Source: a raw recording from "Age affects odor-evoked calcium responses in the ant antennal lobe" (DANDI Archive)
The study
The authors use volumetric two-photon calcium imaging in living clonal raider ants (Ooceraea biroi) to ask whether odour coding in the antennal lobe differs between young, nurse-like ants (about two weeks old) and older, forager-like ants (about two months old). Ants received five general odorants, two alarm pheromones or paraffin oil solvent; odours were at 3% or 48%.

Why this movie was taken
It is one recording of many, not chosen for what it shows: a 61-day-old worker (clonal line B; ie1-DsRed, ObirOrco-QF2, 15xQUAS-GCaMP6s) given 48% 4-methyl-3-heptanone, an alarm pheromone, triggered from 2.4 to 7.4 s. GCaMP6s reports calcium in Orco-positive olfactory sensory axons in the glomeruli. Right antennal lobe; up is lateral, right is anterior, though the picture may be rotated or mirrored. Top row: mean of 4 planes 25-70 µm deep; bottom row: 85-130 µm. Left: fluorescence; right: dF/F against the first 3 volumes (dark grey no change, black a fall, brighter a rise). 40 volumes, 1.21 s apart, 0 to 47.18 s; 0.385 µm pixels. Only 8 of 33 planes are used, so some glomeruli are missed. Planes are aligned in x and y, but depth motion and bleaching are uncorrected and can cause mottling, flicker or slow dimming.

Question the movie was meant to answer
Does fluorescence in the antennal lobe change around the odour pulse, and if so where, when and in which direction?

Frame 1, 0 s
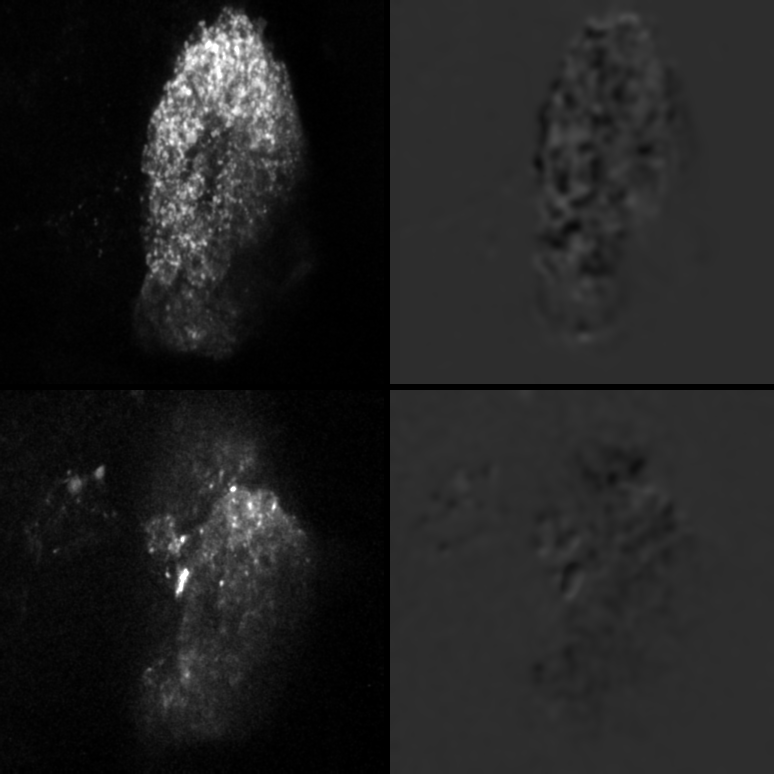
The Orco-positive sensory axons of this 61-day-old ant are at rest, before the odour is triggered at 2.4 s. Their cell bodies lie out in the antenna. In insects generally, each olfactory neuron expresses one or a few odorant receptors with the co-receptor Orco, and neurons sharing a receptor converge on the same glomerulus. There, spikes open calcium channels in the terminals and trigger transmitter release onto projection neurons and local interneurons. GCaMP6s in the axons therefore reports the lobe's sensory input, not its output.

Resting GCaMP6s already shows the terminals as a dense, punctate field in the shallow planes, strongest laterally. A darker cleft inside it probably holds few labelled terminals. The deeper planes are dimmer and patchier, with a few intense spots and streaks that may be axon bundles; scattered light also weakens signal there. Resting brightness mixes reporter level, axon density and basal calcium, so it does not rank activity.

The dF/F map has only fine, mixed rises and falls, fitting noise and slight motion rather than a glomerulus switching on. The test is whether 4-methyl-3-heptanone, an alarm pheromone, recruits a few discrete glomeruli, as earlier work in this species suggests, or many.

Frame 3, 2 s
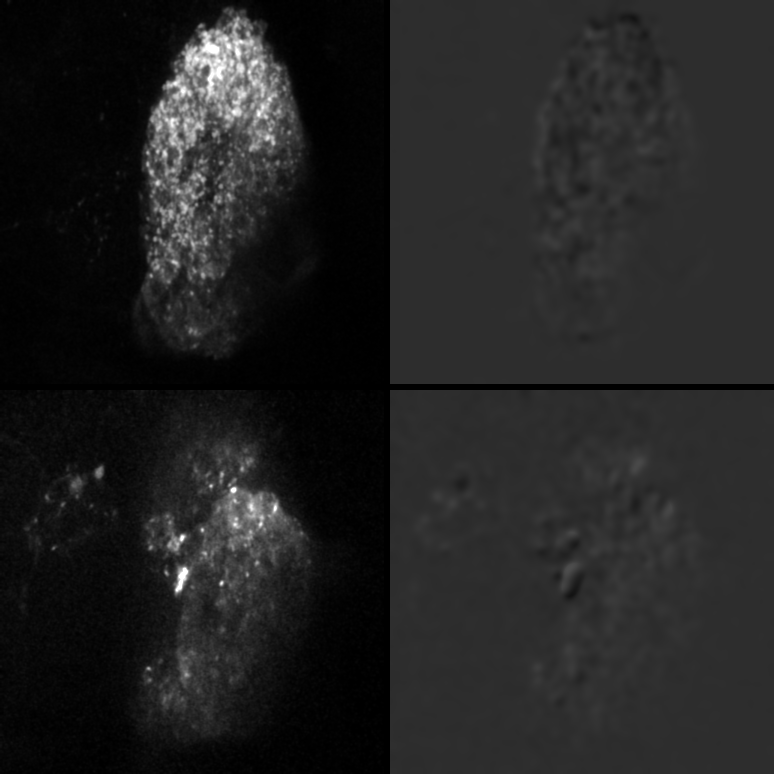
The sensory axons have not visibly responded: the odour is only now being triggered, and it must still reach the antenna, open the receptor-Orco channels and drive spikes to the terminals before GCaMP6s, itself a slow indicator, can brighten. No glomerulus-sized patch of terminals rises in either depth range.

The deep lateral terminals go from below to slightly above baseline and look more sharply punctate, while the bright streak, a possible axon bundle, keeps its brightness but carries paired rise and fall edges that swap sides between the first and third volumes. Calcium entry should brighten a whole glomerulus, so the lobe is probably shifting slightly, perhaps in depth, through muscle or haemolymph movement. Because these three volumes together define the baseline, such opposite signs partly follow from the arithmetic. They set the noise level: an alarm-pheromone response should exceed them, fill a discrete glomerulus and persist over several volumes.

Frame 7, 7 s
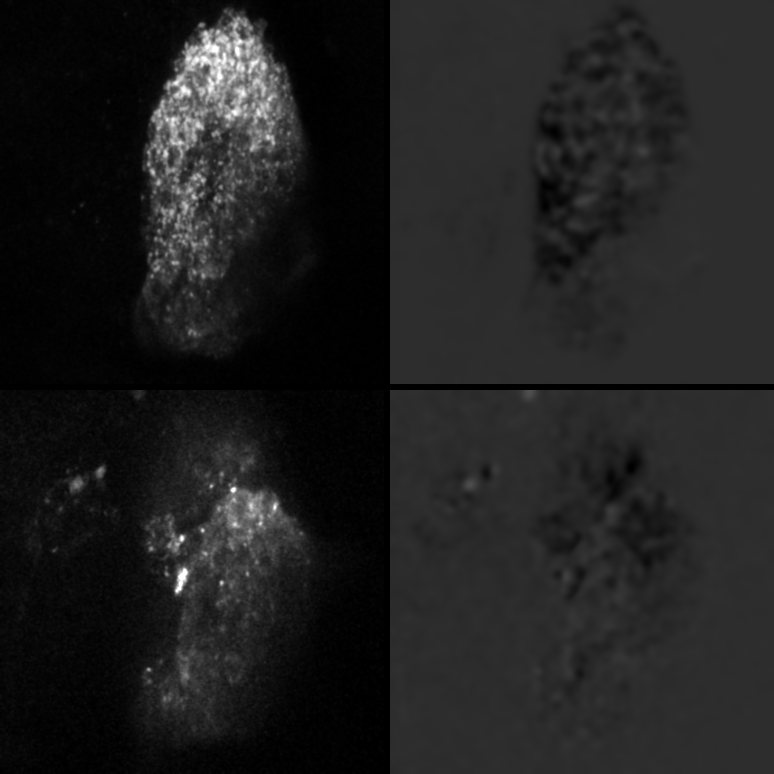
The alarm pheromone has been triggered for almost its full 5 s, yet the sensory axons show no sustained calcium rise in any glomerulus. Instead the shallow terminals fall below baseline, most strongly along the lobe's posterior side and clearest by 7 s.

Two brief rises came near 6 s: a glomerulus-sized ring in the shallow medial lobe, and the deep lateral terminals. Both were gone one volume later, the lateral patch replaced by a fall. GCaMP6s usually decays too slowly for such a reversal, and a thin rim along the deep lobe's edge rose at the same moment, so the lobe probably moved through the imaging planes.

Local GABAergic neurons can reduce calcium entry into sensory terminals, but a mottled fall across many glomeruli, without an excited one, fits tissue movement better, perhaps with some bleaching. Responding glomeruli may lie in unsampled planes, or the odour may arrive late.

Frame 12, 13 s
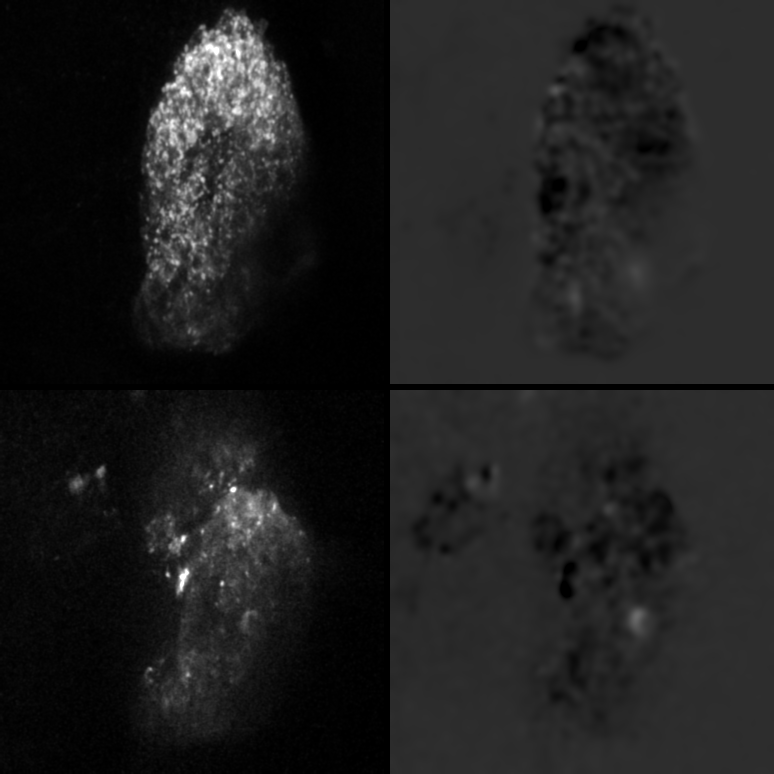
Two small groups of sensory terminals now behave like responding glomeruli. Deep and slightly anterior of the lobe's centre, a compact patch begins to rise near 8 s, is clear by 10 s and reaches nearly 50% above its resting GCaMP6s by 13 s. Its terminals form an arch that was already faintly visible at rest and now brightens in place, which fits calcium entry into axons sharing one receptor better than new tissue moving in. In the honeybee, one class of olfactory axons ends mainly in the outer part of each glomerulus [PMC4148592].

The second group lies in the shallow planes, anterior-medially. It is dim at rest, so the change map plays it down, but its own signal is about a third higher from 8 s and some 80% higher at 13 s. It may be another glomerulus, or the upper edge of the deep one. A narrow medial streak also stays up from 8 s, more weakly.

The onset comes around the end of the trigger, supporting late odour arrival, although slow GCaMP6s kinetics may add delay. Falls deepen elsewhere, including in the bright streak, the separate posterior-lateral cluster and one compact patch on the shallow posterior edge that has dimmed almost steadily since the first volumes. Depth shift and bleaching explain these more easily than inhibition. Overall, input looks sparse, not lobe-wide.

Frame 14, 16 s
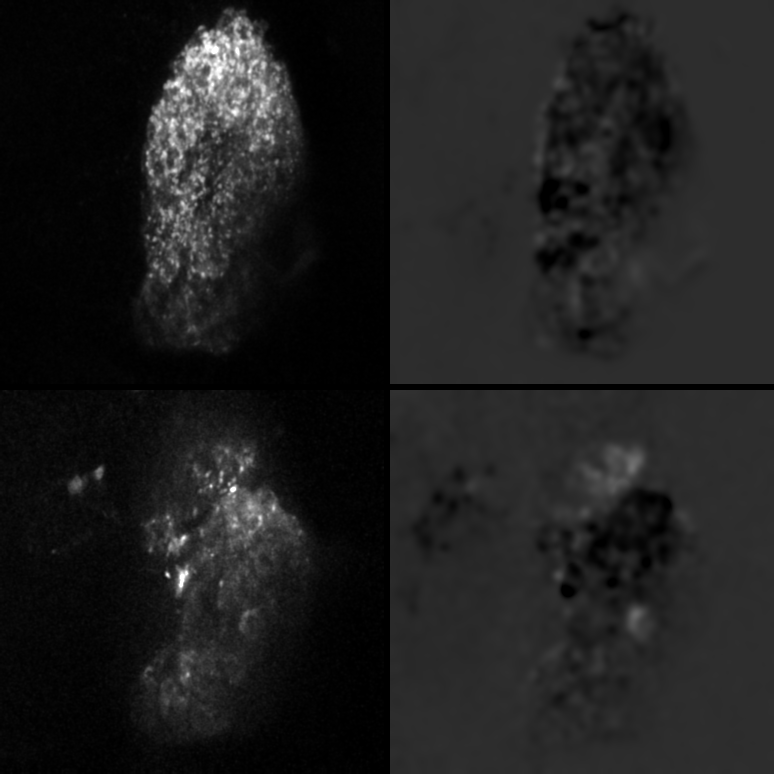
The candidate glomerulus deep and slightly anterior of the lobe's centre is still active about 9 s after the trigger ended, though its rise is slightly weaker than at 13 s. GCaMP6s usually decays within a few seconds, so its axons are probably still receiving some drive, from lingering alarm pheromone or receptor neurons that keep firing. Its rise stays in place while the surrounding tissue changes sign, which strengthens the case for real calcium entry.

The deep lateral terminals are different: they fall at 15 s, then jump above baseline one volume later. Their puncta sharpen in the raw signal just as a wider area of the neighbouring anterior terminals falls. A late second response is possible, but this same cluster flipped near 6 s, and the shallow medial ring seen then also returns faintly. The lobe has more probably shifted in depth, bringing these structures into the sampled planes.

In the shallow planes, the anterior-medial patch drops from its 13 s peak but holds a rise of a third to a half over its dim resting level, so its axons may also still be driven. The medial streak is weakening, and posterior falls persist with shifting borders.

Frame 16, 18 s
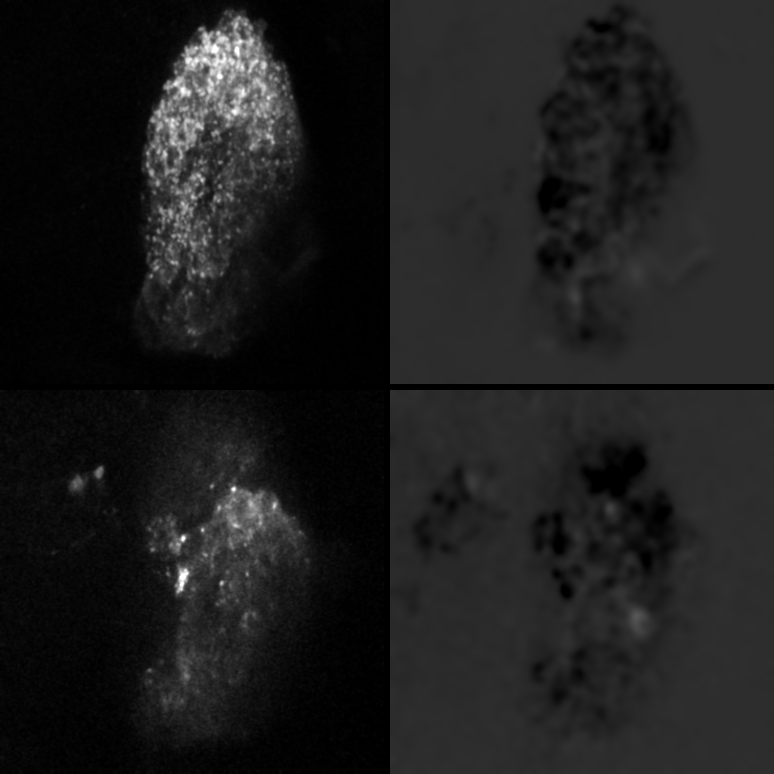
The candidate glomerulus deep and slightly anterior of centre still holds raised calcium nearly 11 s after the trigger ended. Its patch stays in place through 17 s, then looks slightly weaker and more diffuse at 18 s; its arch of terminals looks grainier but is still recognisable. Input from these axons may be starting to subside, but a small depth shift could look the same.

The deep lateral terminals swing from above baseline to far below it within about 2.4 s, passing through a mixed state. Their resting puncta almost vanish from the raw signal, and the deep medial terminals blur and dim in the same volume, while the anterior terminals stay about a fifth below baseline. Calcium clearance or inhibition would hardly remove the texture of two distant clusters together, so the lobe has probably moved them out of the sampled planes. This argues against the late second response considered at 16 s.

In the shallow planes, the anterior-medial patch stays about half above its resting level, largely indifferent to these swings. The medial streak persists weakly rather than steadily fading, and posterior falls remain.

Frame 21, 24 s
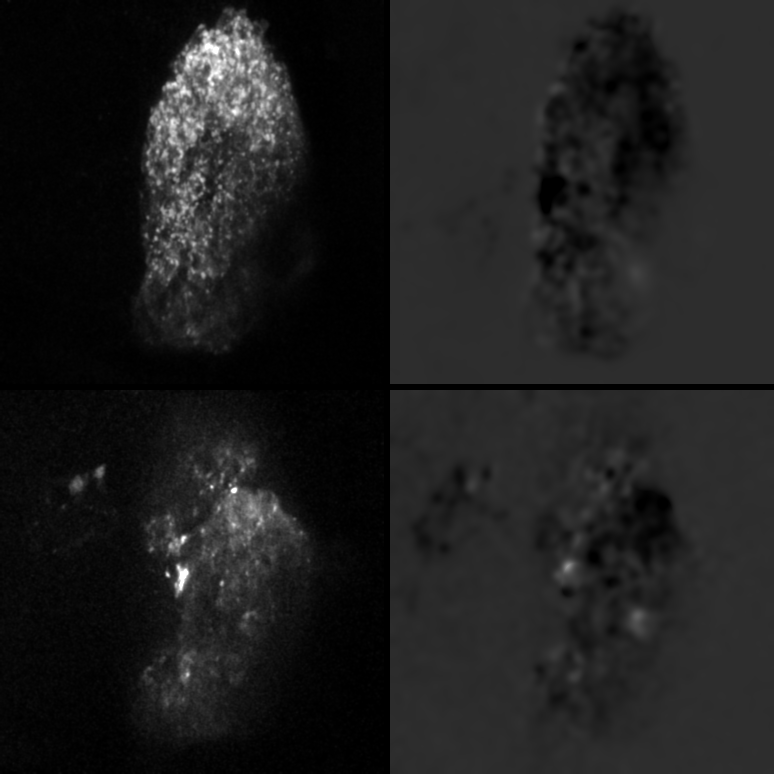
The candidate glomerulus deep and slightly anterior of centre still holds raised calcium nearly 17 s after the trigger ended. Its rise recovers at 19 s, dips near 23 s and returns by 24 s, so the weakening at 18 s was probably lobe movement rather than subsiding input. GCaMP6s decay alone hardly explains such a plateau. Lingering alarm pheromone or prolonged receptor-neuron firing could, but so could a lasting depth shift, since the neighbouring anterior terminals also stay low.

The deep lateral terminals regain their puncta by 21 s, dip, then recover by 24 s, with the deep medial terminals brightening and dimming in step. Two distant groups changing together fit tissue moving through the sampled planes better than separate odour responses. The bright streak gains a growing rise beside a shrinking fall, again suggesting displacement.

In the shallow planes, the anterior-medial patch keeps a plateau of its own, roughly 40-65% above its dim resting level, so it remains a possible second response. The medial streak has sunk almost to baseline and posterior falls persist; no further glomerulus is clearly recruited.

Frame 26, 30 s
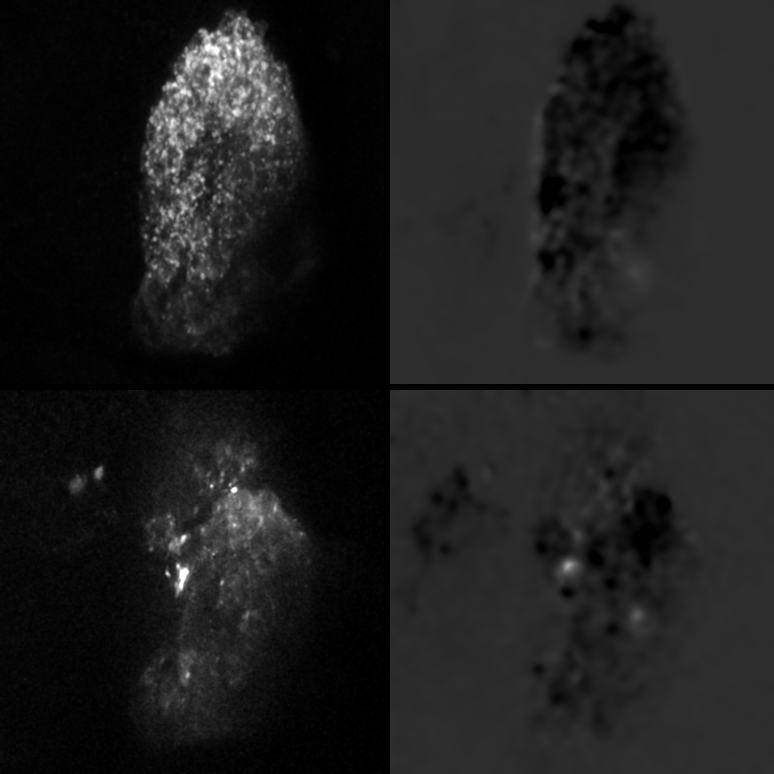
The candidate glomerulus deep and slightly anterior of centre is still above baseline nearly 23 s after the trigger ended, but its calcium may be starting to ebb. Its rise holds through 27 s, weakens at 28 s and stays lower through 30 s, in the same place. Its axons may be receiving less drive as alarm pheromone clears or receptor-neuron firing declines; earlier dips recovered, so a decline is not yet secure. The neighbouring anterior terminals stay far below baseline, so a lasting depth shift still competes with prolonged input.

The bright streak's rise lengthens at 25 s, contracts, lengthens again at 29 s and contracts by 30 s, with changing dark edges. That alternation fits a displaced axon bundle better than repeated calcium entry.

In the shallow planes, falls spread and deepen over the lateral lobe while its puncta persist. Bleaching may contribute, though unevenness favours added tissue shift; widespread presynaptic inhibition is possible but unproven. The anterior-medial patch weakens at 25-28 s, then brightens again at 29-30 s to 60-75% above its dim resting level as the deep candidate ebbs. A tissue shift could restore it, but it may be a separate glomerulus with its own lasting drive.

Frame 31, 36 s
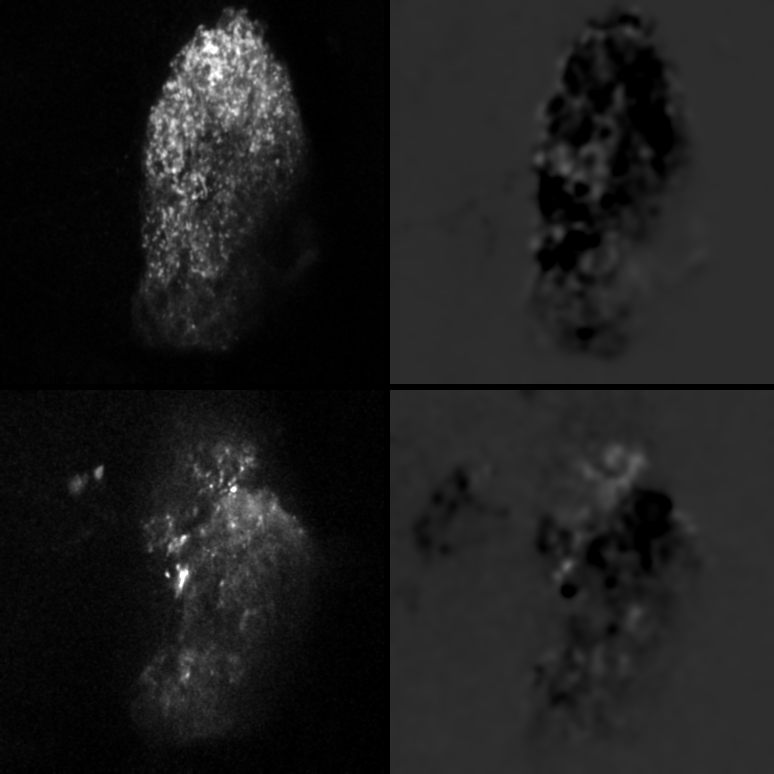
The candidate glomerulus deep and slightly anterior of centre is losing its raised calcium: its rise is still visible at 33 s, then only a weak, diffuse trace from 34 s to 36 s, about 29 s after the trigger ended. The neighbouring anterior terminals stay far below baseline, so the two no longer change together. That weakens a shared lasting depth shift and favours slowly ending sensory drive, probably as alarm pheromone clears or receptor neurons stop firing.

The deep lateral terminals fall at 34 s and jump well above baseline at 36 s, their puncta sharpening in raw GCaMP6s. This resembles a new response, but the same cluster has flipped before, and the shallow terminals change at the same moment, with posterior falls deepening beside new rises that include the medial ring seen near 6 s. Shallow falls also deepen at 31 and 34 s and ease at 33 and 35 s. Bleaching cannot reverse like that, and inhibition would hardly switch so fast, so lobe movement explains the flips, on top of a slow dimming to which bleaching may add.

The shallow anterior-medial patch dips at 31 s but is again about 40% above its resting level at 36 s, outlasting most of the deep candidate's rise.

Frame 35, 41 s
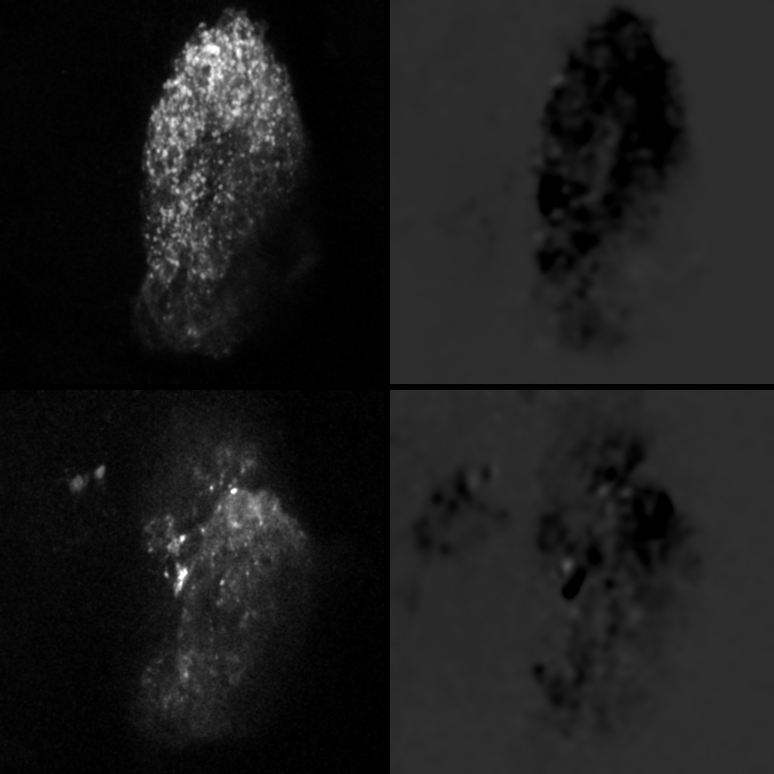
The candidate glomerulus deep and slightly anterior of centre is back near its resting calcium by 38 s: through 39 s it shows only as a faint trace, mainly because the tissue around it has dimmed, and by 41 s, about 34 s after the trigger ended, it barely stands out. Its sensory axons have probably lost most of their alarm-pheromone drive, although movement could hide a small remaining signal.

The deep lateral terminals hold their rise at 38 s, drop below baseline at 39 s and are lower still by 41 s, their puncta dimming in raw GCaMP6s. At the 39 s step the bright streak's dark edge lengthens as its rise shrinks. The shallow terminals keep their old pattern at 39 s and change to broader, smoother falls at 40 s. One lobe movement partway through a volume could explain this lag, if shallow planes are scanned first; inhibition spreading between layers is less likely. The shallow anterior-medial patch follows the same step, holding its rise at 39 s and losing most of it at 40 s, so its drop may be displacement rather than falling calcium. The deep anterior terminals remain depressed, and no new glomerulus is clearly recruited.

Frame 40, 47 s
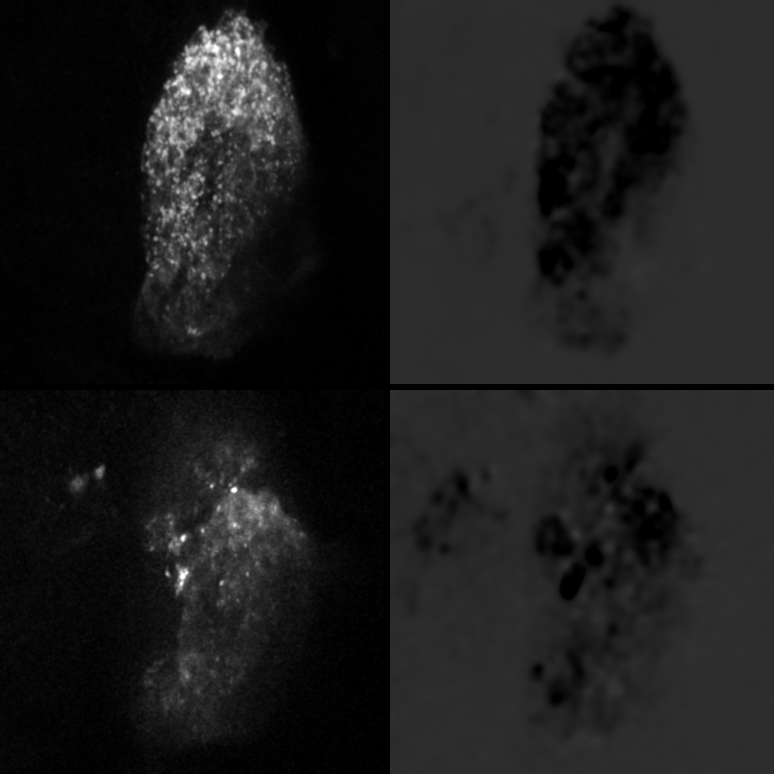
The candidate glomerulus deep and slightly anterior of centre has returned to about its resting calcium: its rise is no longer distinguishable from its surroundings by 47 s, 40 s after the trigger ended. Its sensory axons have probably lost their alarm-pheromone drive, completing a slow rise, plateau and decline that stayed in one place.

Nothing new replaces it. The shallow anterior-medial patch returns to about half above its resting level at 42 s, then nearly vanishes by 44 s. After more than 30 s of mostly raised signal it may be a second glomerulus losing its drive, or the upper edge of the first, though the late on-off steps look like movement. The medial streak is now only a strip that falls less than its neighbours. The deep bright streak loses its last rise and dims to about four fifths of its resting brightness, and terminals just posterior to it fall as well; further displacement is likelier than sudden inhibition. The persistent, slowly deepened shallow falls suggest that bleaching adds to the movement.

Overall, the sampled planes support one clear and perhaps a second prolonged, sparse excitatory input; repeated odour and solvent trials would be needed to confirm them.

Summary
In insects generally, olfactory neurons sharing a receptor converge on one glomerulus, where spikes admit calcium and release transmitter onto projection and local neurons. GCaMP6s here reports that sensory input.

Before the trigger at 2.4 s, the Orco-positive terminals showed only small, mixed changes. During the pulse no glomerulus rose lastingly; brief rises near 6 s reversed within one volume. From about 8 s, one compact glomerulus-sized patch, deep and slightly anterior of centre, gained calcium. It was clear by 10 s, nearly 50% above rest at 13 s, fluctuated on a plateau of about 40% to 27 s, was a weak trace by 34-36 s and was gone by 47 s. A second, dimmer patch, shallow and anterior-medial, rose at the same time, averaged roughly 50% above its low resting level and stayed up, with dips, to about 42 s. It may be another glomerulus or the upper edge of the first. The axons probably received prolonged drive from lingering alarm pheromone or persistent receptor-neuron firing.

Elsewhere, shallow falls spread and deepened, and deep anterior terminals stayed low. The deep lateral terminals flipped sign repeatedly, including a fall at 18 s and a rise at 36 s, most probably because the lobe moved in depth.

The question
Yes, partly. Fluorescence rises in one clear deep glomerulus, starting near 8 s, around the end of the pulse, and probably in a shallow anterior-medial patch beginning together with it. The deep rise is absent at 0 s, strong at 13 s, still raised at 18 s, faint at 36 s and gone at 47 s. Its fixed position, and its independence of the lateral flips, support a real, sparse excitatory input. A second trial of this odour in the same ant shows a weaker, flickering rise at the same site from about 10 s. In that ant isopropanol instead raises broad deep anterior terminals from about 6 s, and two other ants given this pheromone also show long, compact deep rises.

Falls are more widespread, but lobe movement and bleaching explain them better than inhibition. The most compact one, on the shallow posterior edge, begins in the first volumes and recurs in both other trials of this ant, including isopropanol, so it is not specific to the alarm pheromone. The lateral rise at 36 s is not a convincing response; the same cluster also flips in the isopropanol trial.

These few trials, without a solvent control and with only 8 of 33 planes, cannot prove odour specificity, count responding glomeruli or address age.

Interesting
1. The deep glomerulus's calcium rise outlasts the trigger by about 25-30 s, and in another ant a deep rise to this odour is still high at 47 s. In Drosophila, intense pulses make receptor neurons keep firing after the pulse [PMC4994068], and their axons can show prolonged calcium [PMC5960692]; alarm pheromone may also linger. I am fairly confident in the rise, not its cause. Measuring odour at the antenna with a photoionisation detector while recording sensilla, and repeating with shorter pulses, would separate these.

2. The responding terminals form an arch around a dimmer centre, faint at rest, bright at 13 s and still recognisable through 28 s. Sensory axons may occupy mainly the glomerular rim, as one class does in the honeybee [PMC4148592], leaving the core to other neurites. Confidence is low to moderate, because depth shifts alter texture. Finely spaced stacks with synaptic and projection-neuron labels would test this.

3. The deep anterior terminals are depressed at 13 s and stay low to 47 s, even as the candidate recovers. A depth shift or bleaching is likeliest. Inhibition could come from local GABAergic neurons or, as in Drosophila, from odours that silence tonically active receptors in the antenna [PMC5676773]. Confidence in inhibition is low, since the fall is less than half as deep in the repeat trial. Solvent trials, a calcium-independent reference signal and GABA-receptor blockers would test it.

